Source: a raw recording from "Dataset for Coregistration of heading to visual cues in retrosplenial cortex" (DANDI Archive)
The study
The authors image calcium activity in mouse retrosplenial cortex, in local neurons or in axons arriving from the anterodorsal thalamus or higher visual areas, and ask how this region aligns the sense of heading with visual landmarks. Awake, head-fixed mice walk in an air-floated circular chamber with cues on its wall. A motor turns the chamber, so heading relative to the cues changes while the head stays still.

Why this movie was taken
It is one of many recordings, not chosen for what it shows. Male mouse SKKS098; identical cues on opposite walls; whether lights were on is not recorded. One two-photon panel shows axons and boutons in retrosplenial cortex coming from higher visual areas AM/PM, virally labelled with GCaMP (6s in the file, 7b in the paper), brighter when an axon is active. 180 frames, 0.3 s apart, 0 to 53.7 s; 1.82 µm per pixel, about 690 µm across. Chamber still to 3.8 s, then turning at about 20 degrees/s to the end; full turns completed at 22.5 and 40.7 s. Starting heading 118 degrees. Three raw frames averaged per frame, 2x2 binning, slight smoothing, fixed contrast; motion and bleaching uncorrected. Excerpt of a longer recording; orientation may be rotated or mirrored.

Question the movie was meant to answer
Does the fluorescence of these axons vary over the clip, where and when, and does it bear any relation to chamber movement or heading?

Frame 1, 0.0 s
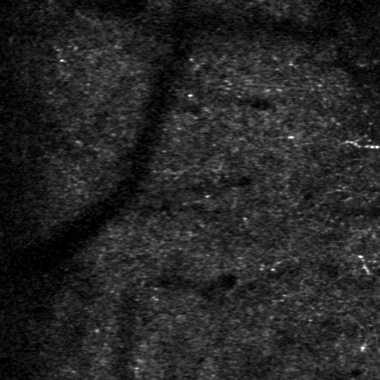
Axons from the higher visual areas AM and PM ramify through this patch of retrosplenial cortex and release transmitter, probably mainly glutamate, from boutons strung along thin shafts. Each spike opens calcium channels in the boutons; calcium binds GCaMP and fluorescence rises within a fraction of a second, then decays over roughly a second or more. The cell bodies lie elsewhere, so every signal here is visual input arriving, not the retrosplenial output. Turning the chamber will sweep the wall cues past a fixed head, testing whether these inputs follow visual motion, particular views, or neither. Identical opposite cues could make a view-driven axon respond twice per turn.

For now the chamber is still, at heading 118 degrees. Most of the labelled neuropil gives a dim, grainy glow, probably many fine axons at low calcium blurred together. One beaded axon stands out over about 70 µm, its varicosities brighter than the shaft, and scattered single boutons shine where other axons probably cross the focal plane. These may be active, or simply rich in GCaMP; one frame cannot tell. The broad dark branching band is probably a blood vessel blocking light, and the smaller dark patches are probably unlabelled somata or small vessels.

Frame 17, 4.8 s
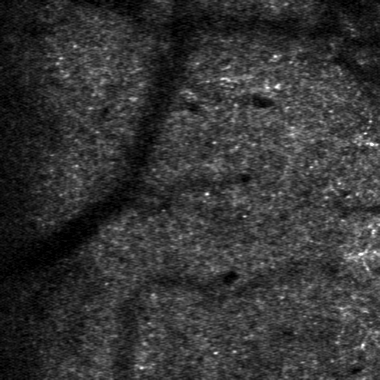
Within about half a second of the chamber starting to turn, many AM/PM axons probably raise their calcium together. The neuropil stays at its still level through 4.2 s, gains about a quarter by 4.5 s and over half by 4.8 s, some 15 to 20 degrees into the turn. The large vessel stays much darker than the tissue, which argues against an even veil of stray light. Branches and boutons stand out most in a cluster below the beaded axon, and in a row of varicosities beside an elongated dark profile. That profile is about 70 by 20 µm and tapers into a thin dark line, so it is probably a small vessel; it is called the upper profile below. Moving cues are a plausible drive. Arousal or walking fits too, although in other mice running on average lowered AM and PM activity during visual stimulation [PMC8967903].

The tissue has also slid by about 3 to 4 µm and probably changed depth: several lone boutons disappear, the beaded axon loses much of its visible shaft, and dark profiles sharpen. Individual boutons therefore cannot yet be called switched on or off. One onset also cannot separate motion from heading.

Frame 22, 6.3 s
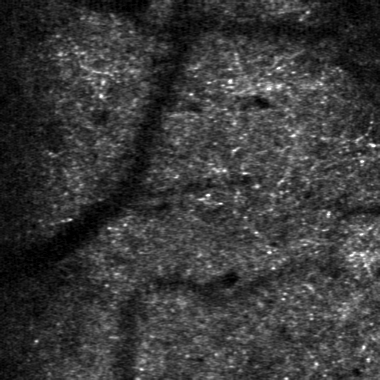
The AM/PM axons stay in their raised calcium state as the chamber reaches roughly 50 degrees of turn: the neuropil glow holds at about 65 to 70% above its still level, and the axon cluster and the varicosities above the upper profile stay bright. Continued firing would sustain this, though GCaMP's slow decay could bridge gaps between bursts.

The brain also shifts, by about 5 µm near 5.4 to 5.7 s, and largely returns, probably because the mouse walks or braces. The upper profile widens, a thin vessel becomes clearer and a curved string of boutons near the cluster vanishes; by 6.3 s the string is back in place. Its loss was therefore probably displacement, not silencing. The glow outlasts the shift, so displacement alone is an unlikely cause of the brightening.

At 6.3 s many boutons and short shafts appear within about 0.3 s, on both sides of the large vessel. Since the profile and string again look much as at 4.8 s, some axons may be newly active. A slightly different depth or less motion smear could also reveal them, so a link to heading remains untested.

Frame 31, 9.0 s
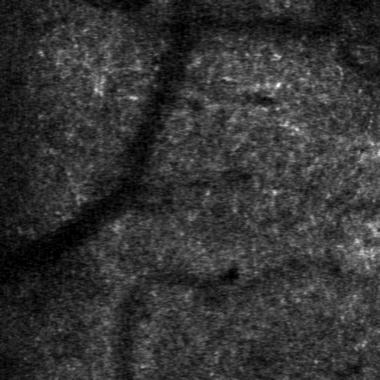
Between 6.3 and 8.4 s the brain holds fairly still, so changes in the AM/PM axons become easier to trust. The shared drive probably eases: the neuropil glow slips from about 70% to 50% above its still level between 7.2 and 8.4 s without a matching shift. Most boutons and shafts persist, but a short row of varicosities below and to one side of the upper profile is brighter by 7.8 s, roughly 75 to 80 degrees into the turn, and stays bright at 8.1 and 8.4 s. Its neighbours and the profile barely change, so activity in one axon is plausible, although a small tilt of the focal plane could do the same. The far-edge beaded axon, the one prominent at 0.0 s, shows both branches clearly again by 7.2 s. It was bright with the chamber still, so turning is not needed to show it.

By 9.0 s nearly all fine boutons and shafts have blurred or vanished, the profile has flattened and vessel edges have softened as the brain slides by about 6 µm, so the tissue has moved rather than the axons fallen silent together. The row remains faintly visible. This sensitivity to movement makes better focus a likelier explanation for the sudden boutons at 6.3 s than new firing.

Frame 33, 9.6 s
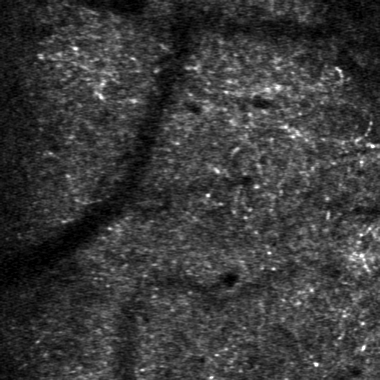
The AM/PM axons were probably never silenced at 9.0 s: the brain settles back and their boutons reappear in all parts of the patch within 0.6 s. At 9.3 s only a few boutons and part of the curved string return while the upper profile is still flat; by 9.6 s the profile has thickened, small dark profiles sharpen and beaded shafts resolve on both sides of the large vessel. Boutons and unlabelled structures recovering together point to less motion smear or a restored depth, which fits the earlier reading. The neuropil glow also climbs again, from about 50% to nearly 70% above its still level, so fresh input around the movement is possible.

The varicosities above and below the profile can be followed throughout, so at least these axons probably keep raised calcium to about 110 degrees of turn. Continued spiking or slow GCaMP decay could sustain it. A hooked axon beside a vessel in the far corner, faint at 9.0 and 9.3 s, is bright again at 9.6 s. It was already clear between 8.1 and 8.7 s, so most of this is a return to focus rather than a new burst. No heading preference can be read from this.

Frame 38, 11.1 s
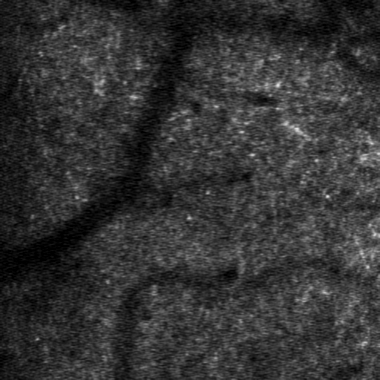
The AM/PM axons show no convincing new burst here, and the patch-wide glow eases from nearly 70% to about 50% above its still level by 10.8 s, as expected if the shared drive slackens. From 9.9 to 10.5 s, roughly 120 to 135 degrees into the turn, the brain is fairly steady and their boutons resolve as distinct varicosities, with thin straight shafts between them. The hooked axon and the curved string remain clear through 10.5 s. A brief burst would probably have begun to fade by then, so these axons either keep firing or simply carry abundant GCaMP.

By 11.1 s, after softening at 10.8 s, both axons and most lone boutons disappear while the upper profile flattens again and the branching vessel near the lower dark profile becomes more continuous. The brain has slid by about 6 µm and probably changed depth, perhaps from a step or brace. The neuropil glow does not fall with the boutons, which argues against collective silencing. The row below the upper profile survives as a blurred streak, and the side cluster stays visible. This loss should not be read as a heading response.

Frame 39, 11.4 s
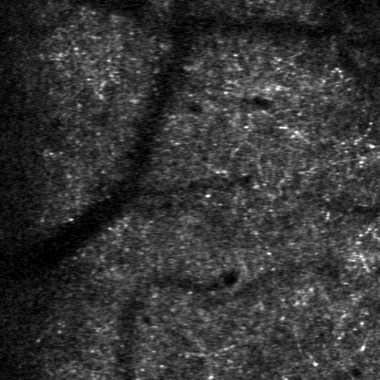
The AM/PM axons regain their boutons within 0.3 s as the brain moves back, which supports displacement rather than silencing at 11.1 s. The upper profile thickens and the lower dark profile rounds up in the same step, and neither carries GCaMP. The hooked axon, the curved string and a branching axon below the lower profile all reappear together, and the blurred streak below the upper profile resolves into separate varicosities. A few lone boutons seen at 11.1 s vanish as others appear, so the focal plane has probably exchanged one set of axons for another.

This is the second loss and recovery in about 2 s, perhaps from repeated steps or bracing. Calcium in the returning axons is probably still raised, or their GCaMP is simply abundant. Some could have fired as well, but the timing near 150 degrees of turn cannot be credited to heading while the tissue moves.

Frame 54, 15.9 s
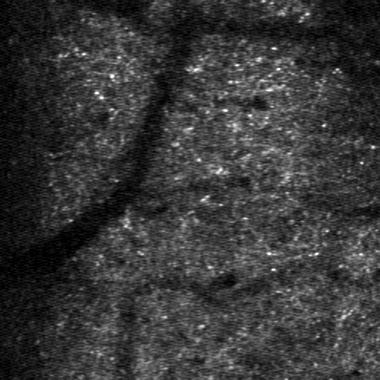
Some AM/PM axons probably lower their calcium as the chamber turns from roughly 145 to 215 degrees, before the brain moves again. The curved string and a long thin axon beneath it are clear through 12.9 s but faint by 13.8 s, the upper branch of the far-edge beaded axon loses about half its contrast by 13.2 s, and the row below the upper profile dims more gradually until 15.0 s. The profile keeps much the same shape, and the hooked axon, though dimmer, and a compact upright pair of boutons persist, so a uniform loss of focus is unlikely. Slower firing followed by calcium clearance fits this, although a slow tilt of the focal plane could also dim selected axons. The shared glow falls too, from about 55% above its still level to about a third by 13.2 s, then recovers part way at 14.4 s.

By 15.9 s, near 235 degrees, the upright pair, the row and much of the side cluster have gone, while other boutons appear and the neuropil brightens on both sides of the large vessel. The profile changes outline too, so a new depth probably explains the exchange of boutons. The glow has climbed since 15.0 s, before the frame blurs, so a widespread rise in axonal activity probably contributes. One rise cannot show heading tuning.

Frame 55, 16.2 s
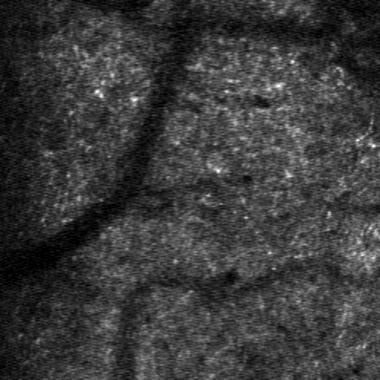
The shared AM/PM signal is at a peak, about 70% above the still level and up from about 35% at 15.0 s, so the inputs have not fallen silent near 240 degrees of turn. Most of the sharp boutons seen at 15.9 s between the large vessel and the far edge are nevertheless gone or blurred, while the lower dark profile narrows, the vessel branch below it becomes more continuous and a faint rounded shadow emerges. These structures carry no GCaMP. A bouton pair across the large vessel and a few others stay almost in place, pointing mainly to a depth change, with some motion smear, rather than a large sideways slide.

The curved shaft ending in a bright varicosity near the far edge is the upper branch of the beaded axon, last clear near 12 s. It is coming back at its old place and is not a newcomer to the patch. Refocusing or renewed firing could bring it back, and the same holds for a bouton cluster below it that brightens. The rising glow probably reflects real input, from cue motion, arousal or the movement itself, but the boutons cannot say which.

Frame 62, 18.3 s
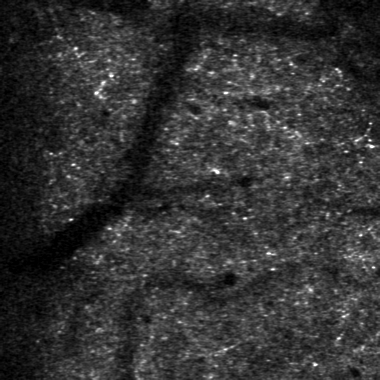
The AM/PM axons probably never lost their calcium when they blurred at 16.2 s. They stay indistinct at 16.5 s, then by 16.8 s boutons sharpen together on both sides of the large vessel, along with the upper profile. Such a joint recovery points to the brain settling back, perhaps after a step, rather than simultaneous firing.

The far-edge beaded axon, the one prominent at the start, resolves fully and stays bright to 18.3 s, near 280 degrees of turn, with an extra bouton beside its end that was not seen before 16.5 s. The hooked axon and a compact bouton pair between the large vessel and the upper profile also persist. Their steadiness over about 1.5 s argues against one brief burst; sustained firing or abundant GCaMP would fit.

The shared drive probably subsides: the glow falls steadily from about 70% to about 45% above its still level while the brain stays within 1 µm of one position from 16.8 s, and the side cluster weakens with it. Sharper focus concentrating light into boutons may add to this. The profile flattens from 17.7 s and a straight axon emerges below the lower dark profile, so depth probably still drifts. No heading preference emerges.

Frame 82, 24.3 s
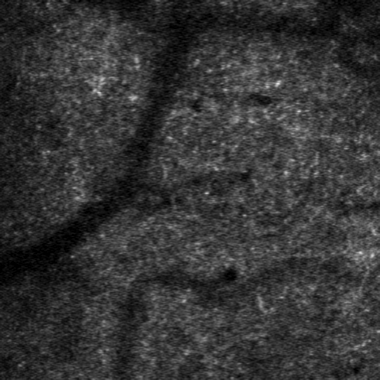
A few AM/PM boutons probably undergo a local calcium burst just before the chamber completes its first turn. A tight group just below the upper profile is inconspicuous at 21.3 s, very bright by 22.2 s and starting to dim at 23.4 s, as GCaMP would report about a second or more of spiking followed by calcium clearance. The profile and nearby boutons change far less, and the brain is almost still from 21.3 to 21.9 s as the group lights up, making a depth change less likely. At 23.4 s a separate pair across the profile brightens, so these boutons probably do not all follow one shared drive. The compact pair nearer the large vessel, in contrast, fades gradually from 18.3 to 22.2 s. The shared glow, by comparison, stays low and nearly flat from 20.4 to 23.4 s.

The burst falls close to the starting heading, but one occurrence cannot show tuning; the next passage, near 40.7 s, is a better test. By 24.3 s boutons blur everywhere, the vessels broaden and other shafts appear, while the neuropil glow rises. The brain has probably moved in depth rather than its inputs having fallen silent, and the movement may even come with more input.

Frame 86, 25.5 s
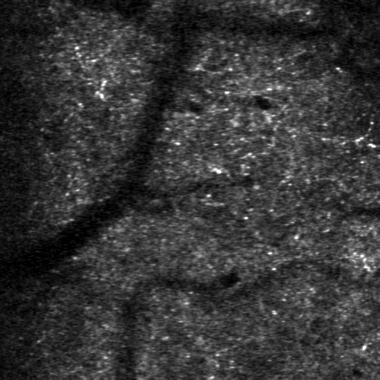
The AM/PM axons resolve again as the brain settles, which supports displacement rather than silencing at 24.3 s. The recovery is halting: boutons and the upper profile sharpen at 24.6 s, soften together at 24.9 s, then return by 25.2 s and are crispest at 25.5 s. Repeated steps or bracing would probably do this. The shared glow stands about 50% above its still level, up from about 30% before the movement, so the inputs as a whole probably rose with it.

A short bouton cluster beside the side branch of the vessel appears at 24.6 s and stays bright even through the softening, so its axon probably carries high calcium or abundant GCaMP. The far-edge beaded axon behaves differently: faint at 24.6 and 24.9 s, it strengthens over the last two frames, more than most neighbours. A burst is plausible, but the profile's outline changes too, so depth could explain it.

This is the same axon that was bright at the start, and its return about 60 degrees into the second turn lies half a turn from its bright spell after 240 degrees. Identical opposite cues could produce that, but the axon was also bright with the chamber still and from about 70 to 155 degrees of the first turn, and motion accompanied several of its appearances. A half-turn preference is therefore poorly supported.

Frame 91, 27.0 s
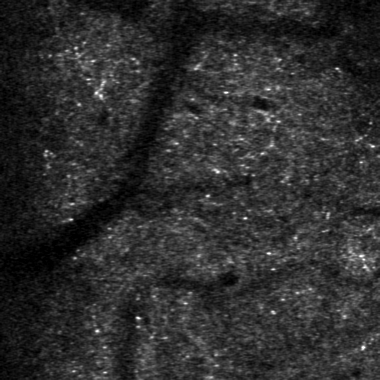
Several AM/PM axons probably end a spell of raised calcium as the chamber turns from about 60 to 90 degrees into its second turn. The far-edge beaded axon stays bright through 26.1 s, then fades to a few beads by 27.0 s. A long thin shaft just below the upper profile is clearest at 25.5 to 26.1 s and weaker by 27.0 s. The pace fits GCaMP losing calcium after spiking slows. The shared glow falls at the same time, from about 50% to 30% above its still level, while from 26.1 s the brain stays within 1 µm of one position. Several lone boutons keep their places and much of their brightness, which gives the burst suggested at 25.5 s modest support. The bouton cluster beside the vessel's side branch also dims late.

Other inputs differ: across the large vessel, a small bouton group emerges by 26.1 s and persists, so its axon may be firing. Boutons beside the lower vessel branch appear only from 26.7 s. There the vessel outline changes too, so slow depth drift probably contributes. Heading tuning remains unproven.

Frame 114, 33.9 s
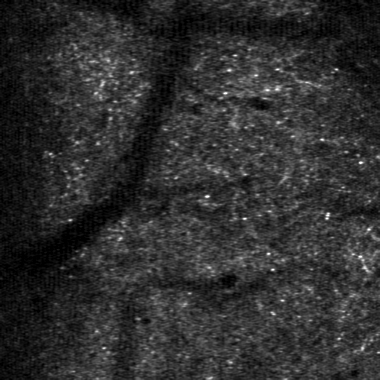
Different AM/PM axons probably fall quiet and become active in turn as the chamber goes from about 90 to 225 degrees of its second turn, while the shared glow stays low, about 15 to 30% above its still level. The shaft and string below the upper profile are clear at 27.0 s, weaker by 28.2 s and mostly lost by 29.4 s, consistent with calcium clearing after spiking slows. A pair above the profile brightens briefly at 28.2 s. Between 30.6 and 31.5 s, a thin shaft beyond the profile lights up, then dims by 33.9 s, while an upright bouton pair near the far edge strengthens by 32.7 s. Nearby lone boutons and the profile hold their places, so local activity is plausible.

Depth still contributes: detail is soft at 30.6 s, and boutons beside the lower vessel branch disappear by 31.5 s. A beaded axon inside the side cluster sharpens from 31.2 s. The far-edge beaded axon, by contrast, does not return: its upper branch is at background and its main shaft fades to a trace. That axon was visible around 100 to 155 degrees of the first turn, so its weakness through the same headings now argues against a fixed preference there, unless the plane has left it.

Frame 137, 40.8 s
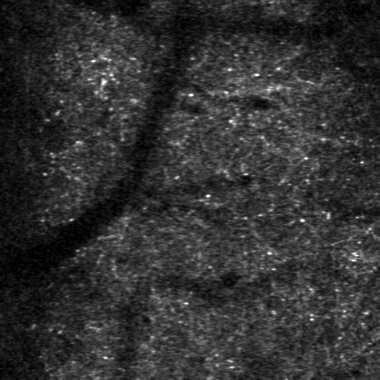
A branching AM/PM axon below the upper profile probably fires a burst about 250 degrees into the second turn. Its shaft, absent at 33.9 s, is bright at 35.1 s, still clear at 36.3 s, fragmented by 37.2 s and gone by 38.4 s, consistent with GCaMP calcium clearing after spiking. The same shaft was bright at 25.5 to 26.1 s, some 60 to 70 degrees into this turn. Its two spells therefore lie about half a turn apart, as an axon driven by the view of identical opposite cues would show. It was at most weak at these angles in the first turn, and a group of short bright streaks nearby returned both times, so a recurring depth could mimic this. The upright bouton pair dims between 35.1 and 36.3 s, whereas a lone bouton nearby stays bright throughout, so the inputs do not share one drive. Across the large vessel, a compact cluster strengthens by 37.2 s and remains bright.

The second turn is now complete. The tight group beside the profile that flared at 22.2 s shows no comparable flare at 39.6 or 40.8 s, near the same heading. That weakens a heading explanation for that burst, although a changed focal plane could hide those boutons.

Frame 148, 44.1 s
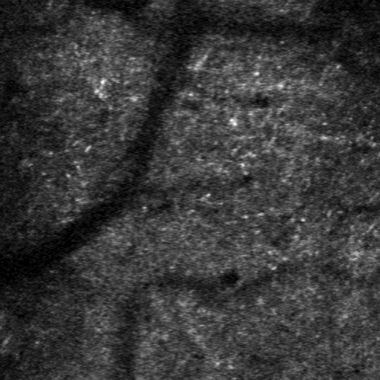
A few AM/PM boutons below the upper profile and to its large-vessel side probably undergo a local calcium burst about 35 to 40 degrees into the third turn. Present but modest by 41.4 s and dim at 42.0 s, they are very bright by 42.6 s and still prominent at 43.5 s, as GCaMP would report continued spiking or slow clearance, while the profile and several lone boutons nearby change much less. The inputs above the profile also strengthen by 42.6 s, and a short shaft next to the large vessel emerges, so several axons may be active, although a small tilt could contribute. These boutons lie about 60 µm from the group that flared at 22.2 s, so this is a different site, not a repeat, and it says nothing about whether the earlier burst was tuned to heading.

By 44.1 s the brain has probably shifted in depth: fine boutons blur on both sides of the large vessel, the profile loses definition and vessel edges change. The neuropil glow has risen from about 30% above its still level at 42.0 s to about 50%, beginning before the blur, which argues against collective silencing and suggests more input around the movement.

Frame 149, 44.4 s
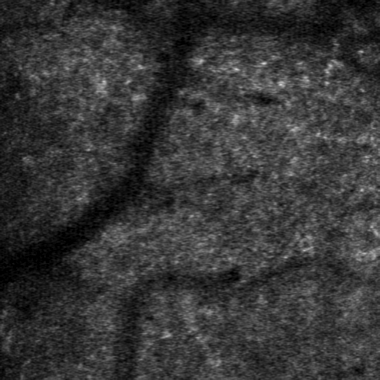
The AM/PM axons are probably being carried out of the focal plane as the brain moves further, sliding by about 7 µm, some 75 degrees into the third turn. The bright boutons below the upper profile shrink to a faint smudge within 0.3 s, faster than GCaMP would normally clear calcium, and lone boutons on both sides of the large vessel blur with them. Tissue without GCaMP changes too: the upper profile stretches into a thin dark streak, and the lower dark profile merges into a more continuous vessel branch. Both behave as vessels dipping through the plane would.

A hooked group of boutons appears toward the far edge, beside a dark vessel, and the nearby side cluster remains bright. Either could be firing, but a new depth explains the newcomers more simply. The neuropil glow holds near 55% above its still level, so collective silencing is unlikely, and no heading response can be read here.

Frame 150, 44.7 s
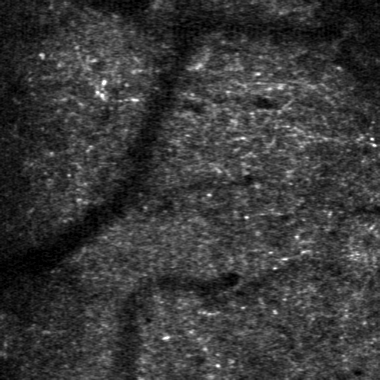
The brain probably settles back within 0.3 s, bringing a different set of AM/PM axons into focus at about 80 degrees of the third turn. Boutons sharpen on both sides of the large vessel, and long thin shafts resolve above and below the upper profile, one running to a pair of bright varicosities at the far edge. The pair sits where the far-edge beaded axon ends, so that axon is probably reappearing. The profile thickens from a streak to an oval, and the thin vessel extending from the lower dark profile fades where a beaded axon now appears. That exchange points to depth rather than simultaneous firing, and the loss of the hooked group near the far-edge vessel supports its being a newcomer to the plane.

The boutons below the profile that flared at 42.6 s remain only a soft patch despite the better focus. Their calcium may have cleared by now, or the plane may not have returned fully. Neither the brightest group across the vessel nor the far-edge pair can yet be credited to heading.

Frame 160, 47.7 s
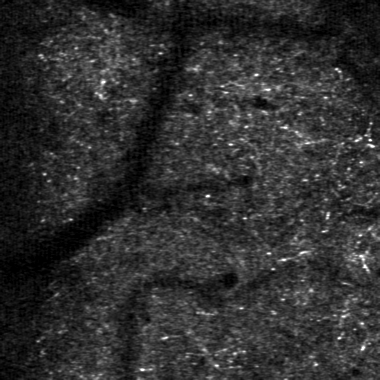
The far-edge beaded axon probably keeps its calcium high as the chamber turns from about 80 to 140 degrees of the third turn. The bright pair seen at 44.7 s becomes the full branched axon by 45.3 s and stays visible through a patch-wide softening at 46.2 s, so sustained firing or abundant GCaMP fits better than one brief burst. It was also visible around 70 to 155 degrees of the first turn, but in the second it had faded by about 90 degrees, so its timing does not repeat cleanly.

That softening hits the upper profile too, so it is probably another brain movement. By 46.8 s many new boutons stand out toward the far edge, but a small dark profile below has also enlarged, so depth may explain them better than a shared burst. The shared input then drops: the glow falls from about 65% to 35% above its still level between 46.8 and 47.7 s with no detectable slide, a pace that suits calcium clearance. The compact cluster across the large vessel dims progressively through 47.1 s.

The upright bouton pair near the far edge strengthens by 46.8 s, around 120 degrees. It is the pair that strengthened near 200 degrees of the second turn, so a fixed heading preference is unlikely.

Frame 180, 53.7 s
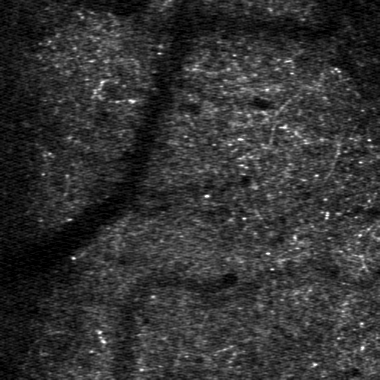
Some AM/PM axons probably lower their calcium while others become active as the chamber turns from about 140 to 260 degrees of its third turn. The shared glow sinks to about 20% above its still level by 49.2 s in a nearly still brain, recovers as the brain moves, and reaches about 55% at 52.8 s with no new displacement, so that last rise is probably real input. At 49.8 s boutons blur everywhere and the upper profile flattens, then both recover by 50.7 s. The branched far-edge axon, bright through 48.6 s, returns incompletely and ends as a few boutons. Calcium clearance is plausible, but so is an incomplete return to the old depth.

Two long, curved shafts then emerge, clearest from 52.5 s. The one below the profile is the branching axon that was bright near 65 and 260 degrees of the second turn, so it reappears near one of the same headings a full turn later. Bouton groups also brighten across the large vessel, while a thin vessel fades to a small dark spot, so slow depth drift probably contributes. The upright pair stays bright from 50.7 s, arguing against narrow tuning in that axon.

Over this clip, fluorescence rises at turn onset and later varies among axons. Most bursts do not repeat with heading; the branching axon is the best candidate, and uncorrected movement keeps it tentative.

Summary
AM and PM axons carry visual input into retrosplenial cortex. Spikes admit calcium into their boutons and GCaMP brightens quickly, then fades more slowly. With the chamber still, the neuropil was dim, apart from a far-edge beaded axon and some lone boutons. Between 4.2 and 5.1 s, within about a second of turning, it rose by roughly two thirds across the patch. It never returned to the still level, but waxed and waned, with peaks near 6.6, 9.6, 16.2, 25, 46.8 and 52.8 s and a low near 30 s. Single axons varied separately: boutons flared beside an unlabelled profile, probably a small vessel, at 22.2 s, and a different group about 60 µm away at 42.6 s; a branching axon lit at 25.5 to 26.1 s, 35.1 to 36.3 s and after 52 s. These pass for activity because nearby structures changed less. The brain also slid by up to 7 µm, notably at 9.0, 11.1, 24.3, 44.4 and 49.8 s, with a smaller shift and probable depth change at 16.2 s. Boutons and unlabelled structures then blurred together, usually while the glow held or rose, so these losses were probably displacement, not silencing.

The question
Yes, fluorescence varies, and it bears some relation to both movement and heading. Chamber movement: the patch-wide rise follows turn onset and outlasts the tissue shift. A second recording of the same field brightened similarly with shifts under 2 µm, from a heading 60 degrees away, so neither focus nor one view explains it easily. One of three clips from another mouse barely brightened, and arousal or walking remains possible.

Heading: most conspicuous bursts did not repeat. The 22.2 s flare had no counterpart near 40 s, the 42.6 s flare was at another site, and the far-edge axon was bright even with the chamber still. The branching axon was brightest near 65 and 260 degrees of the second turn, about half a turn apart, and again near 250 in the third. It was weak in the first turn. Many boutons taken together give a clearer, modest sign. Across 338 sites followed in both recordings, heading profiles matched at the same heading (mean correlation 0.15) and at the opposite one (0.10), and were negative at right angles (about -0.09). Mismatched sites gave zero within 0.02, and vessel structure in the steady frames gave no match. That is what inputs driven by the view of identical opposite cues would do. Few turns, residual movement and unknown lighting leave it provisional for any single axon.

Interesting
1. The half-turn repeat suggests AM/PM axons deliver a two-fold, view-like signal. Many rat retrosplenial neurons also show two-fold tuning in two-fold symmetric rooms, and related multidirectional tuning could persist in darkness [PMC9761682]. Whether these axons follow the cues is a guess; more turns, cue removal and darkness, with depth corrected, would test it.

2. One lone bouton keeps nearly the same place from 0.0 to 53.7 s, even in displaced frames. It was dimmer with the chamber still than during turning, which speaks against an autofluorescent granule, though depth could contribute. Spectral imaging and reversible silencing of AM/PM would distinguish tonic firing from abundant GCaMP.

3. The shared glow was higher after five of six brain displacements than shortly before. Behaviour may drive both, but in other mice running on average lowered AM and PM activity during visual stimulation [PMC8967903], and shifts of a few micrometres can themselves change bouton brightness [PMC7318612]. Body video with a structural marker could separate these.

